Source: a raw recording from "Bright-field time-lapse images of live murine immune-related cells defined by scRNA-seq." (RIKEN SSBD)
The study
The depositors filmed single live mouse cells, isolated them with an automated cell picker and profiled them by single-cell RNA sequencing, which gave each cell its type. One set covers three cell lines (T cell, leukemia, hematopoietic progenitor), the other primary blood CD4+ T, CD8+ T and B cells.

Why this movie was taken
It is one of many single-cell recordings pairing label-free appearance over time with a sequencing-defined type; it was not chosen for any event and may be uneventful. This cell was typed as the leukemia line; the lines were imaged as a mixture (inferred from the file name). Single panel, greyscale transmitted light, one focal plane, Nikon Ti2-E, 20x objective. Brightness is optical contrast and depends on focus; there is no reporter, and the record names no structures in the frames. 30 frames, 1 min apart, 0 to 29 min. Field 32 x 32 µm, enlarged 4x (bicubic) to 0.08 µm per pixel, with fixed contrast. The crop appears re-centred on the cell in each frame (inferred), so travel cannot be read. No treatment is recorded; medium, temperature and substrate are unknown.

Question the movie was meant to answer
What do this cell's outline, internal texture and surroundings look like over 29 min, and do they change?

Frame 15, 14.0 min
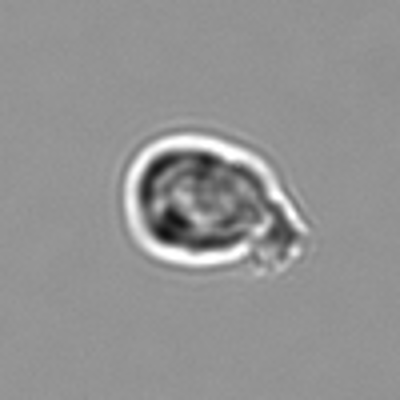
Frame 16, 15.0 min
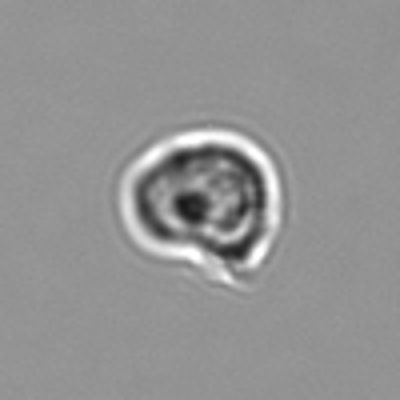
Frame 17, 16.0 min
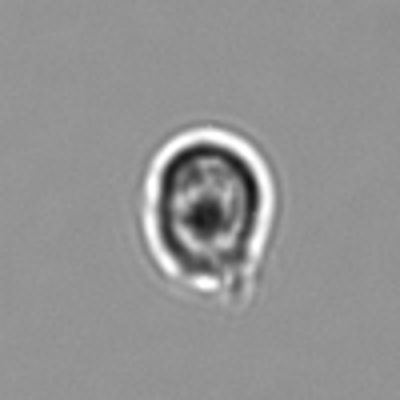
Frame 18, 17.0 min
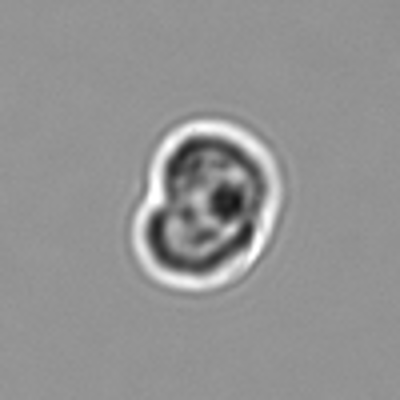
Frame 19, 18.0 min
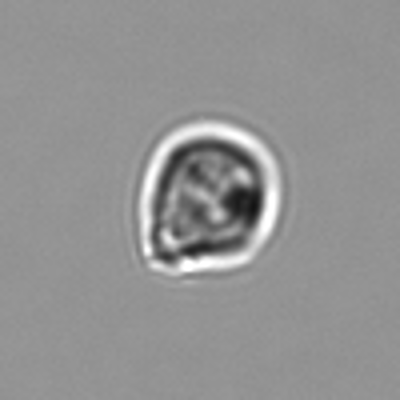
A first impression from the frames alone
The protruding site may march around the margin in one sense, in two runs, like a slow circus movement. Seen: from 14 to 18 min the active site steps clockwise from the lower right flank through the lower pole to the lower left corner, about 100° in 4 min. After one jump to the upper right at 19 min, activity goes to the lower right (21-22 min), the lower pole (23-24 min) and the lower left corner (25 min), again clockwise at roughly similar pace. The notes treat the second series as switches to unrelated patches. Known: in some dissociated embryonic cells a bleb propagates around the circumference ('circus movement'). Inference: a circumferential cortical wave could replace the picture of random sites. With 1 min sampling, jumps could mimic a march, and neither 0-13 min nor 26-29 min shows the same order.

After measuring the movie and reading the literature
Leukemia cell's shifting protrusions show no proven march
In this one mouse leukemia cell the place that pushes out steps clockwise for a few minutes, perhaps twice, but then moves just as far the other way, and over the 30 frames the order cannot be told from chance; the one-minute frames leave irregular fast waves untested.

The mechanism, a wave circling the cortex, cannot be tested here: there is no marker and one frame per minute. What can be tested is whether protrusion sites advance in one sense. In 6 of 6 movies (this cell and five siblings) there is no significant excess of one sense.

The described order is partly there. From 14 to 18 min the strongest bulge moves 99 degrees clockwise, in two real steps and two pauses, through a ragged lobe, a flap, strands, a smooth lobe and a corner. The second series, 21-25 min, appears only when I correct sites by eye, and its first step is reversed. Then, from 25 to 29 min, the site moves 108 degrees counter-clockwise.

Two same-sense runs in the chosen window are suggestive (p = 0.054), and in synthetic movies such a pair appears in 94% with marches and 2% with uniformly random sites. But this cell's sites cluster on its lower right side, which makes chance runs likelier. Using its own sites and allowing for the choice of window gives p = 0.11 to 0.25, and keeping step sizes while flipping signs gives 0.13 to 0.43. The sign test alone finds only 40% of brief marches, so weak or rare marches remain possible.

The cell body also shifts. A dark inclusion crosses near the projected centre in the first run and later climbs counter-clockwise. At 25-28 min the protrusion keeps a near-constant angle from it while moving 54 degrees, most simply a turning axis. That is inference: the inclusion may move inside the cell, the second series survives this correction, and other frames show large relative jumps. A single plane cannot separate marching from rolling, and minute-spaced frames can join separate protrusions into an apparent march.

Local persistence is mixed: significant by halo phase (p = 0.002), not by three other measures.

Published cortical waves around mouse blastomeres have 80-150 s periods. A regular wave in that range would still give steps of one sense at this sampling, and none is seen; irregular waves, or periods dividing the frame interval, stay untested. The nearest match is known pseudopod behaviour in free-living amoebae, where new protrusions favour the neighbourhood of old ones and alternate sides. The record reports nothing on this.

The march is best taken as a probable chance ordering in one cell, with some turning of its axis.

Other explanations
1. Slow one-sense or intermittent cortical wave (circus-like). For: two cw eye runs in the window (p 0.054; 94% against 2% in synthetic movies); run 2 survives inclusion correction. Against: p 0.11-0.25 once the window is allowed for, 0.13-0.43 with sign-flipped steps, no run 2 by tracker, equal ccw run, no excess in 6 of 6 movies. About 0.08.

2. Fast wave undersampled at 1 min. A regular wave of period 80, 100, 150, 300, 600 or 900 s would still give 27-29 steps of one sense in 29; only a period dividing 60 s (30 s tested) gave none (120 s is ambiguous by arithmetic). The data exclude regular waves at those periods, not irregular or intermittent ones. About 0.05.

3. Random independent sites with a preferred side, no turning. For: clustering and both-way steps. Against: steady site-inclusion angle at 26-29. It is hard to separate from the leading explanation.

4. Rolling of the cell with a fixed patch. For: inclusion crosses near the centre with less darkness (112 against about 135) in run 1. Against: changing forms and large site-inclusion steps. About 0.1 as sole cause.

5. Projection, cropping or sampling. Re-centring cannot make angles, which are about the cell's own centre, but it hides travel. One plane cannot separate in-plane marching from rolling, and 1-min sampling can link separate protrusions into a march. These could have produced the apparent order. Focus or display drift below 0.02.

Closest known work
NEAREST OPENED: PMC3212573 (passages), amoeboid pseudopods: new ones favour the direction of existing ones and alternate left and right. Same: a preferred side with both-way steps. Differs: Dictyostelium, second-scale sampling. Nothing is left as new beyond one more cell.

PMC3305346 (passages): curvature waves in non-adherent Dictyostelium, about 36 um/min, front to back on alternating sides. Differs: not one-sense circling, and too fast for 1-min frames.

PMC8982894 (passages): periodic cortical contraction waves travelling around mouse blastomeres, 80-150 s. Same idea as the proposed wave. Differs: embryo cells, regular period; a regular wave of that period would show here as a one-sense excess and does not.

PMC9337749 (opened): bleb review; no match for circus, circumference or rotation.

Abstracts only: PMC12148041, PMC10553818 and PMC5614560.

No circus-movement paper was found; that analogy is established knowledge only.

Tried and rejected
Four site measures (radial peak, halo gap, weighted vector, halo phase); only the radial peak gives run 1, none gives both runs without eye correction. The vector measure at a looser tolerance gives a different cw run at frames 20-24 (83 deg) and a ccw run at 25-30 (175 deg), shuffled p 0.22. Halo gap lands on varied places for smooth lobes. Main radial peak gives two long runs of opposite sense, shuffled p 0.084. Plate15_58 by radial peak also gives two runs of opposite sense, p 0.032 uncorrected over many tests, and its frame 11 outline is spoiled by a foreign object; plate9_79 has a stalked bulb. Edge velocity was not used because whole protrusions appear and vanish between frames. My earlier statement that 80-150 s waves would be hidden by sampling was wrong for regular waves and is withdrawn.

